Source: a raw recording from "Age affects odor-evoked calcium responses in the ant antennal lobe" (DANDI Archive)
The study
The authors image odour responses in living clonal raider ants (Ooceraea biroi) and ask whether odour coding differs between young, nurse-like workers (about two weeks old) and older, forager-like workers (about two months old). Stimuli are five general odorants and two alarm pheromones at 3% or 48%, or the paraffin oil solvent.

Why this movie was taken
It is one of many recordings in that comparison, not chosen for what it shows, and may be uneventful. A 20-day-old clonal line B worker (ie1-DsRed, ObirOrco-QF2, 15xQUAS-GCaMP6s) is given 48% 4-methyl-3-heptanol, an alarm pheromone, triggered from 2.4 to 7.4 s. GCaMP6s reports calcium in Orco-positive olfactory sensory axons in the glomeruli of the right antennal lobe (up lateral, right anterior; the picture may be rotated or mirrored). Top: mean of 4 planes 25-70 µm deep. Bottom: mean of 4 planes 85-130 µm deep. Left: fluorescence. Right: dF/F against the first 3 volumes (dark grey no change, brighter a rise, black a fall). 40 volumes, 1.21 s apart, 0 to 47.18 s; 0.385 µm per pixel. Only 8 of 33 planes are used, so some glomeruli are missed. Planes are aligned in x and y only; depth shifts can cause flicker or mottling, and bleaching slow dimming.

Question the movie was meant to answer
Does calcium in the glomeruli change around this pheromone stimulus in a young ant, and if so where, when and for how long?

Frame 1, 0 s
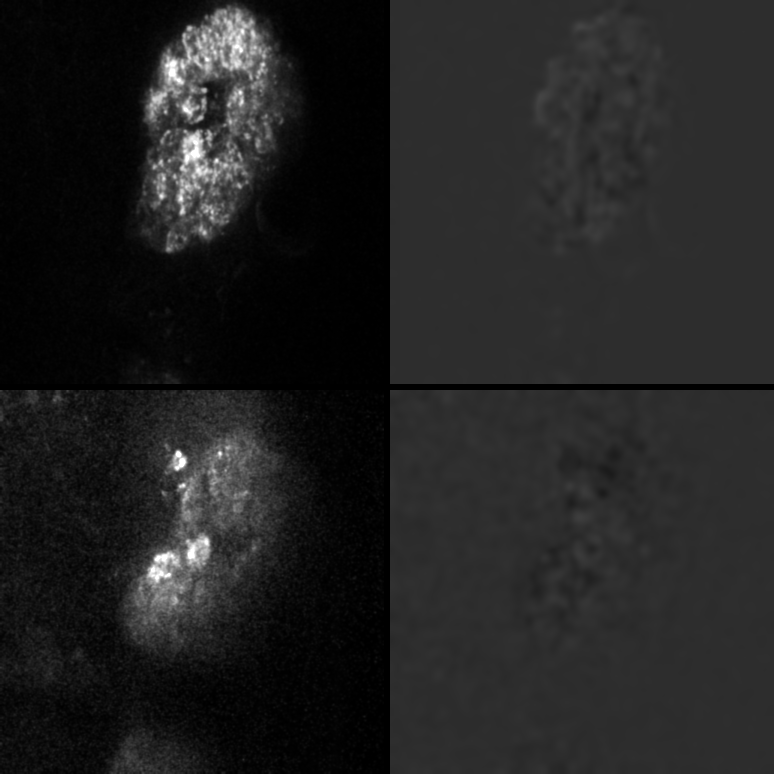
The olfactory sensory axons in this ant's right antennal lobe are at rest, about 2.4 s before the pheromone is triggered. Their cell bodies sit in the antenna. In insects generally, each sensory neuron expresses one or a few odorant receptors alongside the co-receptor Orco, and neurons sharing a receptor converge on the same glomerulus, where they synapse onto projection neurons and local interneurons. Clonal raider ants have around 500 glomeruli, reflecting their expanded receptor family. When odour opens receptor-Orco channels, spikes reach the axon terminals and calcium enters, so GCaMP6s reports the sensory input to each glomerulus rather than the output of the lobe.

The resting axons already outline the lobe: densely packed, granular terminals surround a dark, sparsely labelled core in the shallower planes, while the deeper planes are dimmer, with two neighbouring bright glomeruli and a small bright cluster at the lobe's edge. Those could have higher resting calcium, more GCaMP or denser axons; one frame cannot say. The dF/F shows only faint mottling with no glomerulus-shaped rise, as expected because this volume is part of its own baseline. The test is whether 4-methyl-3-heptanol recruits a few glomeruli or many, and for how long.

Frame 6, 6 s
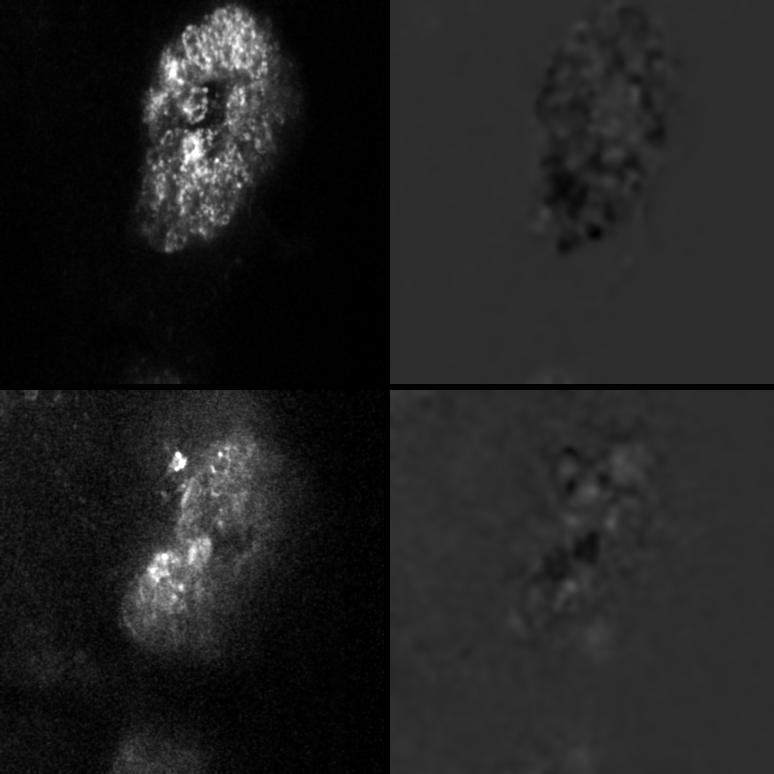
The sensory axons show no clear, sustained calcium rise about 3.6 s after the pheromone trigger. Earlier imaging in this species found that alarm pheromones recruit only a few glomeruli, so a responsive one could lie outside the eight planes, or the odour may have reached the antenna late.

The main change is a fall: from about 4 s, GCaMP6s signal drops in patches across one half of the shallow lobe, then partly recovers by 6 s. Inhibition could do this, through odour suppressing receptor neurons or local interneurons dampening their terminals. Brain movement in depth is more likely, because patchy falls and rises sit side by side, similar mottling preceded the trigger, and by 6 s the two bright deep glomeruli have dimmed while finely outlined terminals come into view nearby. The ant may be moving in response to the alarm odour, but its behaviour is not visible. The faint deep rises therefore cannot yet be called responses.

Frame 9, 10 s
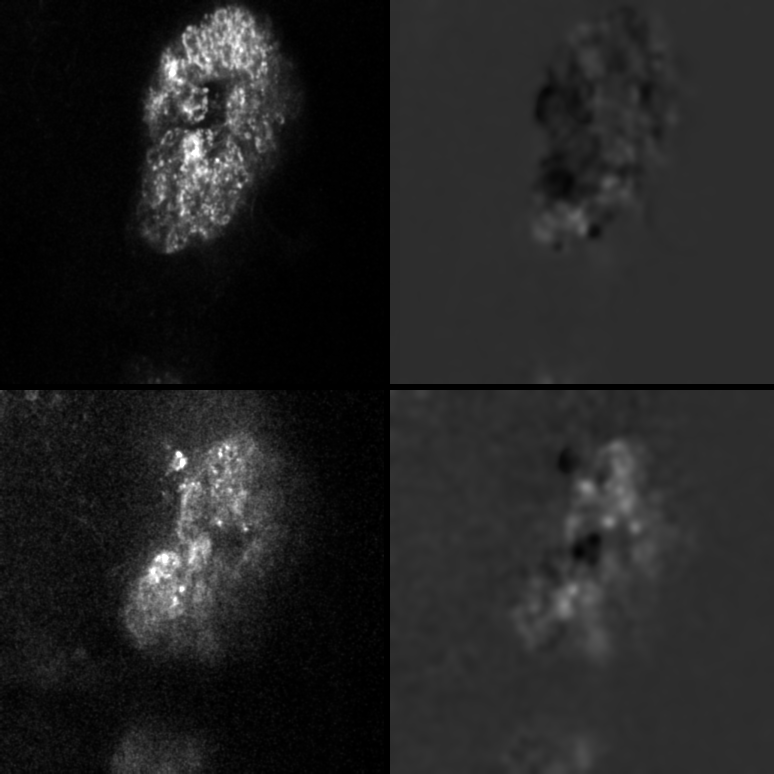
The receptor axons of one small deep glomerulus are probably beginning to answer the pheromone, inside a wider brightening that looks more like movement. Two spots about 8 µm apart, just beyond the two resting-bright glomeruli, stand out from 7 to 8 s, and the stronger is about 40% above rest at 10 s, some 2.3 s after the trigger ended. In another recording of this ant with the same odour and dose, the same place starts to brighten at 7 to 8 s. There the spots are arcs on the rim of a single ring-shaped glomerulus, so here too they probably belong to one glomerulus. The late start may reflect slow delivery or slow build-up of the odour at the antenna.

The rest of the deep lobe gains GCaMP6s signal as grains and patches, strongest at 10 s. Its slow, same-direction growth rules out simple flicker, but the repeat recording shows no such broad gain, so tissue probably entered these planes from another depth. One of the two bright glomeruli stays dim while its neighbour returns almost to rest. The shallow axons change in both directions, falling along one side while the tip beside it brightens, which also fits movement.

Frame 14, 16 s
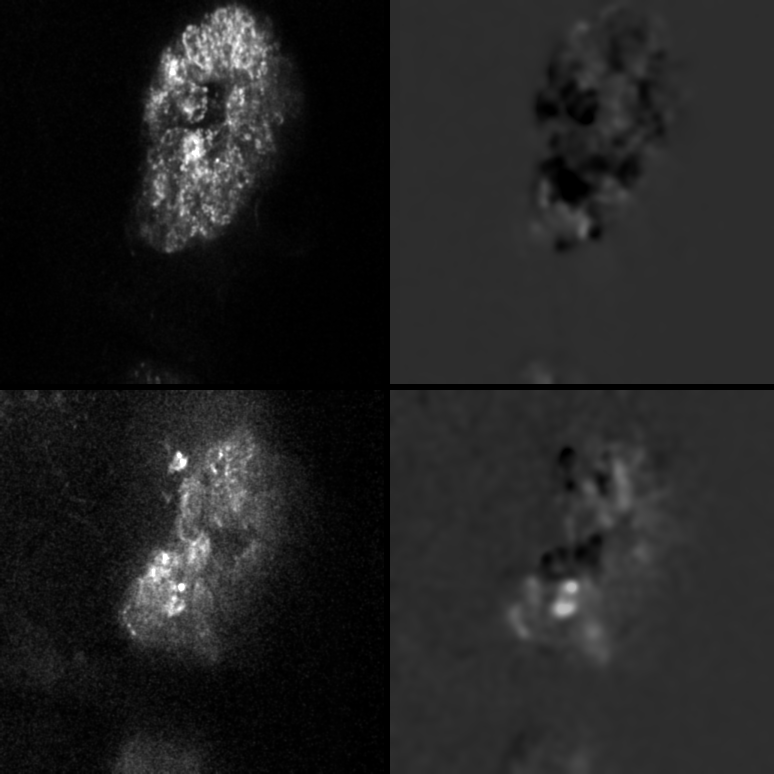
The small deep glomerulus now gives the clearest sign of a calcium response to the pheromone. Its two spots brighten sharply by 11 s and peak at 12 s, when the stronger is about twice its resting GCaMP6s level, while the surrounding deep axons are less than a tenth above rest. In this ant's other recording with the same odour, the same glomerulus also peaks at 12 s. Its signal rises there while its surroundings fall, so displacement alone is a poor explanation. With the related alarm pheromone 4-methyl-3-heptanone the same glomerulus brightens sooner and more strongly. A peak almost 5 s after the trigger ended suggests that odour lingers at the antenna or that the receptor neurons switch off slowly. In carpenter ants, projection-neuron responses often take several seconds to fade after an odour ends (PMC2841603).

A rim at the lobe's margin and a diffuse patch on the glomerulus's other side brighten with it, and both also do so in the same-odour repeat; they are further candidate responses. All three dip together at 14.5 s and recover at 16 s, although the axons around them hold their level. That could be a brief dip in odour drive, but movement confined to a few planes is not excluded.

Elsewhere the lobe still moves: shallow axons show deeper patchy losses beside persistent gains, and the two resting-bright glomeruli are about a tenth below rest.

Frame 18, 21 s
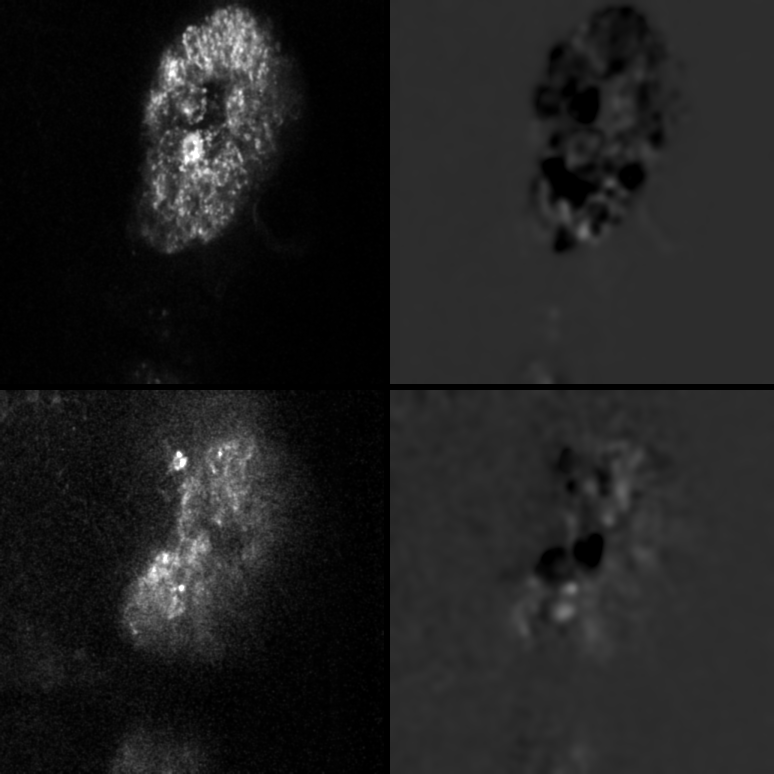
The responding deep glomerulus loses much of its calcium signal between 18 and 21 s, some 11 to 13 s after the trigger ended. It holds steady to 18 s and then drops, its stronger spot from more than 80% above rest to about 30%. The rim at the lobe's margin and the diffuse patch fade over the same period. In the repeat with the same odour this glomerulus is still bright at 21 s, so the drop here may combine the end of the response with a shift in depth.

The two deep glomeruli that were brightest at rest darken further, the one farther from the lobe's edge by about a third and the nearer by about a fifth. The nearer one falls by about as much in two other recordings of this ant, with either alarm pheromone, so its loss is not a chance displacement; bleaching or a slow decline of resting calcium would fit. The farther one does not behave the same way each time, which favours movement there. Inhibition through lower spontaneous firing or through local interneurons remains possible for both.

Movement does continue: shallow losses spread, and a thin curved fibre comes into view outside the lobe, where odour-evoked terminal calcium should not appear. Bleaching probably adds to the broad dimming.

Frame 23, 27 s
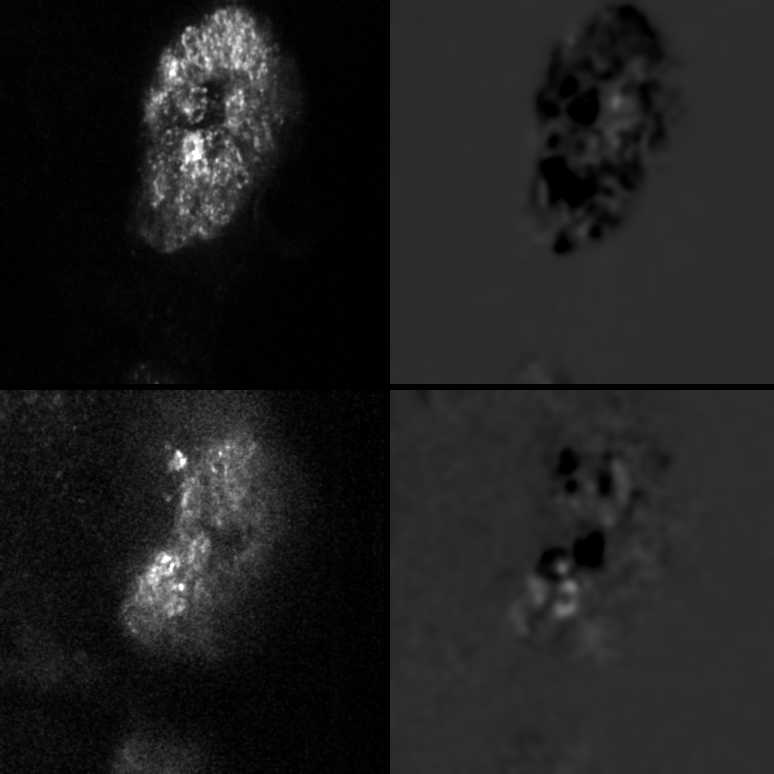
The responding deep glomerulus keeps a weaker calcium signal, still about a third above rest at 27 s, almost 20 s after the trigger ended. It stays near this level from 21 s, partly as a ring, while the deep axons around it are about a tenth below rest. A slow tail of the pheromone response is the likeliest reading, because in the same-odour repeat this glomerulus also stays above its surroundings at this time. Lingering odour or slow receptor shut-off could sustain it.

The antennal lobe jerks briefly in depth around 24 s. GCaMP6s signal drops across most of the shallow lobe in that one volume, the dark core widens and the pattern of terminals changes, then largely returns by 25 s. Changed structure along with the drop points to displacement rather than calcium clearing and refilling. Faint labelled structures outside the lobe also reappear at 24 s, as they did at 21 s. The deep axons hardly follow, perhaps because planes are scanned in turn and a short movement missed them, so the glomerulus's signal survives the jerk.

Of the two glomeruli brightest at rest, the one nearer the lobe's edge regains signal in part of its area and the other stays dark. This uneven change fits shifting tissue better than renewed receptor firing.

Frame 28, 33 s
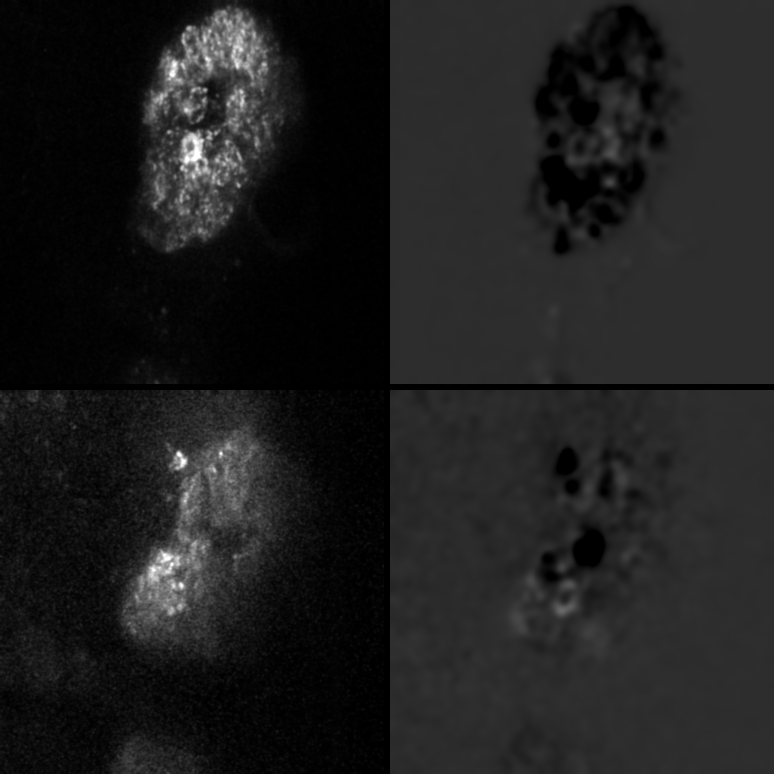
The calcium signal in the responding deep glomerulus is fading toward rest, and no new response appears 25 s after the pheromone trigger ended. Both of its spots weaken around 29 to 31 s and partly recover by 33 s as a ring. At 33 s the glomerulus as a whole is only slightly above rest, while the axons around it have dimmed to about a tenth below, so a small remnant of the response is probably left. The same-odour repeat fades over a similar period.

The lobe also keeps changing around it. At 29 s the shallow GCaMP6s losses spread and the gain beside the dark core disappears, but the earlier pattern is back by 30 s, a milder disturbance than the one at 24 s. By 33 s the losses have multiplied again while grains near the core brighten, and faint labelled specks reappear outside the lobe, which points to tissue entering from another depth.

A bright shallow glomerulus is ring-shaped as well. In honeybees, receptor axons of most glomeruli end in the outer cortex and leave the core free (PMC3807565), so a ring may simply be a slice through a glomerulus's middle. The deep glomerulus farther from the edge stays dark throughout, a lasting loss that fits displacement better than prolonged inhibition.

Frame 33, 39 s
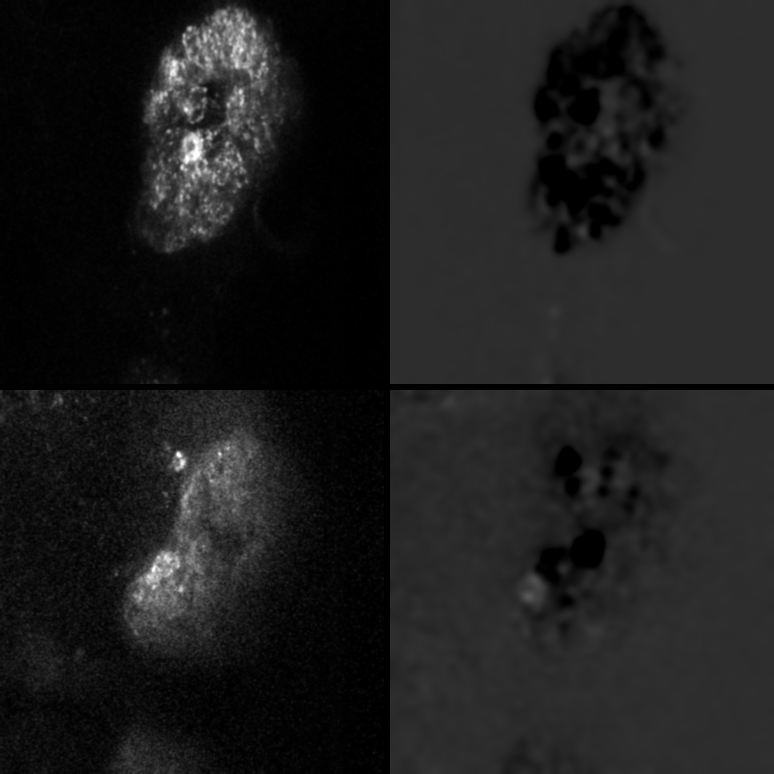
The probable pheromone response of the small deep glomerulus is over. Its GCaMP6s gain disappears within one volume at 34 s and the spots are below their resting level by 39 s. The abruptness is probably partly movement, because the surrounding deep axons and the edge cluster drop in the same volume. The loss lasts, however, and in the same-odour repeat the glomerulus is below rest by this time too, as expected once receptor drive has ended and general dimming takes over.

A neighbouring patch, nearer the lobe's margin, brightens from about 36 s and persists. Rising some 29 s after the trigger ended, it could be spontaneous receptor firing, but displaced terminals entering the planes are likelier, because the adjoining resting-bright glomerulus darkens again over the same period and the repeat recording shows no such gain.

In the shallow lobe, rings and grains beside the core brighten at 38 s and mostly fade by 39 s. The pattern of terminals departs farther from rest at that moment than at the 24 s jerk, while specks and the curved fibre outside the lobe come into view around then, so this is another brief shift in depth. The widespread shallow losses persist, probably from displacement with some bleaching.

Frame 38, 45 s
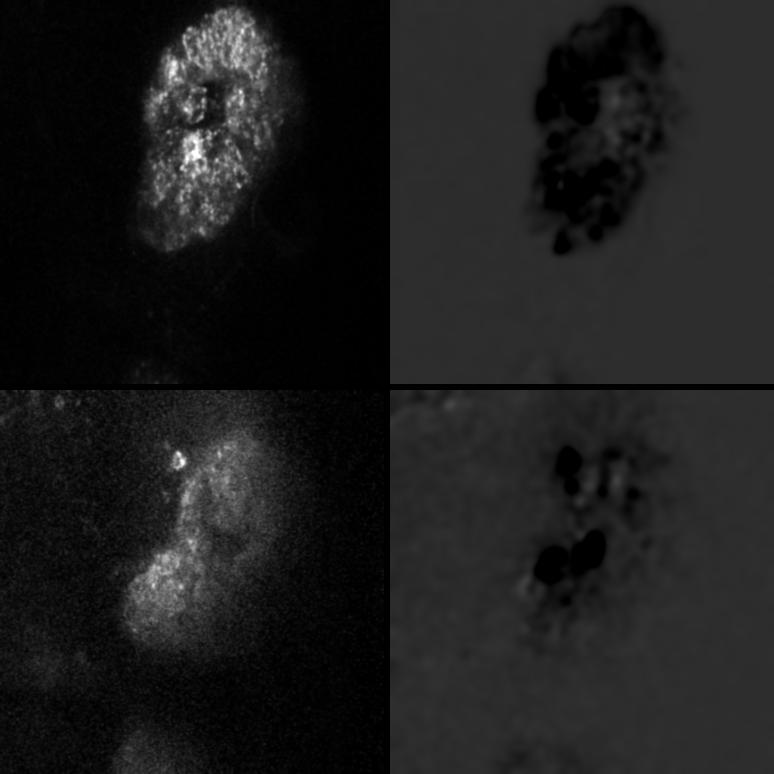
The sensory axons show no new calcium rise tied to the pheromone, more than 37 s after the trigger ended, and the glomerulus that probably responded stays below its resting level. The deep patch near the lobe's margin, which seemed persistent at 39 s, was temporary: its GCaMP6s gain spreads at 41 s, then fades until little remains at 45 s. Spontaneous receptor firing could do this, but as it fades the adjoining resting-bright glomerulus darkens across nearly its whole area, so the planes are probably cutting different tissue.

In the shallow lobe, losses are broadest at 40 s, just as labelled tissue far outside the lobe brightens, then ease by 41 s: another short jerk in depth. Losses in both resting-bright deep glomeruli outlast it. The one farther from the edge has lost more than half its signal and is largely replaced by different structure, which favours displacement. The nearer one loses somewhat less in this ant's two other recordings, so bleaching or a slow fall in resting calcium probably contributes there.

With the recording nearly over, the earlier rise in the small deep glomerulus remains the best candidate response, and movement this large could hide weaker ones elsewhere.

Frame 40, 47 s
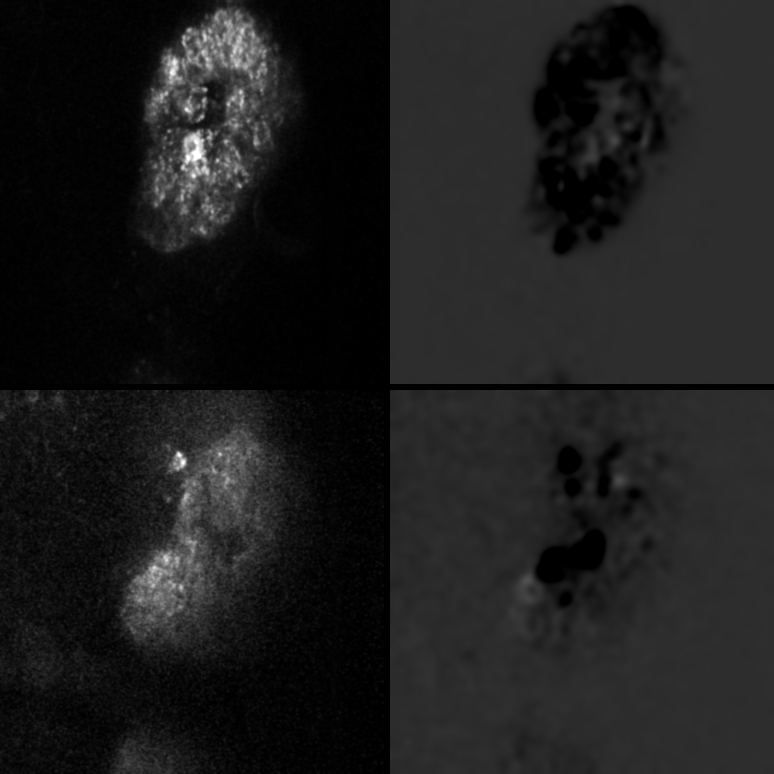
The recording ends with the sensory axons quiet, almost 40 s after the trigger ended, and the small deep glomerulus that probably answered 4-methyl-3-heptanol is below its resting level. At 46 s the lobe makes one more brief shift in depth: shallow GCaMP6s losses spread as faint labelled tissue outside the lobe brightens, and both changes largely reverse by 47 s.

In the deep lobe, a small ring beside a resting-bright glomerulus stands out at 46 s and is still there at 47 s. It could be spontaneous receptor firing, but its appearance with the shift favours terminals moving into the planes. Both resting-bright glomeruli and the edge cluster stay well below baseline, so the tissue sampled at rest has probably not fully returned, with bleaching adding to the loss.

The young ant therefore probably did register the pheromone, through a late and slowly fading input to one small deep glomerulus and perhaps two places beside it. Other responsive glomeruli may lie outside these eight planes or be hidden by movement. Solvent trials and depth-corrected volumes would show how much of the rise belongs to the odour itself.

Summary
Olfactory sensory axons carry odour signals from the antenna into glomeruli, where they contact projection neurons and local interneurons. GCaMP6s here reports calcium in those axons. In other work, axons sharing a receptor converge on one glomerulus, so an odour should brighten particular glomeruli after it arrives.

At 0 s, dense terminals surround a sparsely labelled shallow core, and two deep glomeruli and an edge cluster are brightest. From about 4 s, signal falls in patches on one side of the shallow lobe. Broad deep grains and patches brighten between 7 and 10 s, probably through movement. Within them, two spots on what is probably the rim of one small deep glomerulus begin to rise at 7 to 8 s, climb steeply by 11 s and peak at 12 s, the stronger at about twice its resting level. They dip at 14.5 s, recover, drop after 18 s to about a third above rest, and are back at rest by 34 s. Both resting-bright glomeruli darken gradually and are well below baseline at 47 s. A patch near the deep margin brightens from 36 s and fades by 45 s. Brief disturbances around 24, 38, 40 and 46 s, with tissue outside the lobe appearing at several of them, show repeated movement in depth, with some bleaching.

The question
Probably yes. The best-supported change is in one small deep glomerulus beside the two resting-bright ones. It starts about 5 s after the trigger, peaks near 12 s (almost 5 s after the trigger ended), stays strong to about 18 s and leaves a weaker tail to about 33 s. In another recording of the same ant with the same odour and dose, the matching glomerulus rises at 7 to 8 s, peaks at 12 s and fades by about 30 s, although the rest of that lobe does not brighten. With 4-methyl-3-heptanone it responds sooner, by 5 s, and more strongly. A rim at the lobe's margin brightens in all three recordings, and a diffuse patch beside the glomerulus brightens in the two with 4-methyl-3-heptanol; these are weaker candidates. The broad deep gain at 7 to 10 s, the shallow mottling and the late patch are not supported as responses. Movement distorts the amplitude and probably the abrupt drop at 34 s, no solvent trial of this ant was compared, and glomeruli outside the eight planes are untested.

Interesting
1. The response starts late and outlasts the trigger by many seconds, and 4-methyl-3-heptanone acts faster on the same glomerulus. The alcohol may reach or leave the antenna more slowly, or its receptor may bind it less well. The timing is clear in this ant, but the cause is a guess. Measuring odour arrival at the antenna and testing several doses would separate these.

2. The responding glomerulus forms a ring in this ant's other recordings and partly at 27 and 33 s here, as does a bright shallow glomerulus. Axons may end mainly in an outer cortex, as in most honeybee glomeruli (PMC3807565), leaving the core to other neurites. I am confident of the rings but unsure of the layering in this species. High-resolution stacks with presynaptic and projection-neuron labels would test it.

3. The lobe shifts in brief jerks as well as changing slowly. Muscle contractions or attempted alarm behaviour could pull on the brain. I am fairly confident of movement, but a link to the pheromone is a guess. Filming antennae and mandibles during pheromone and solvent trials, with depth tracking, would test it.

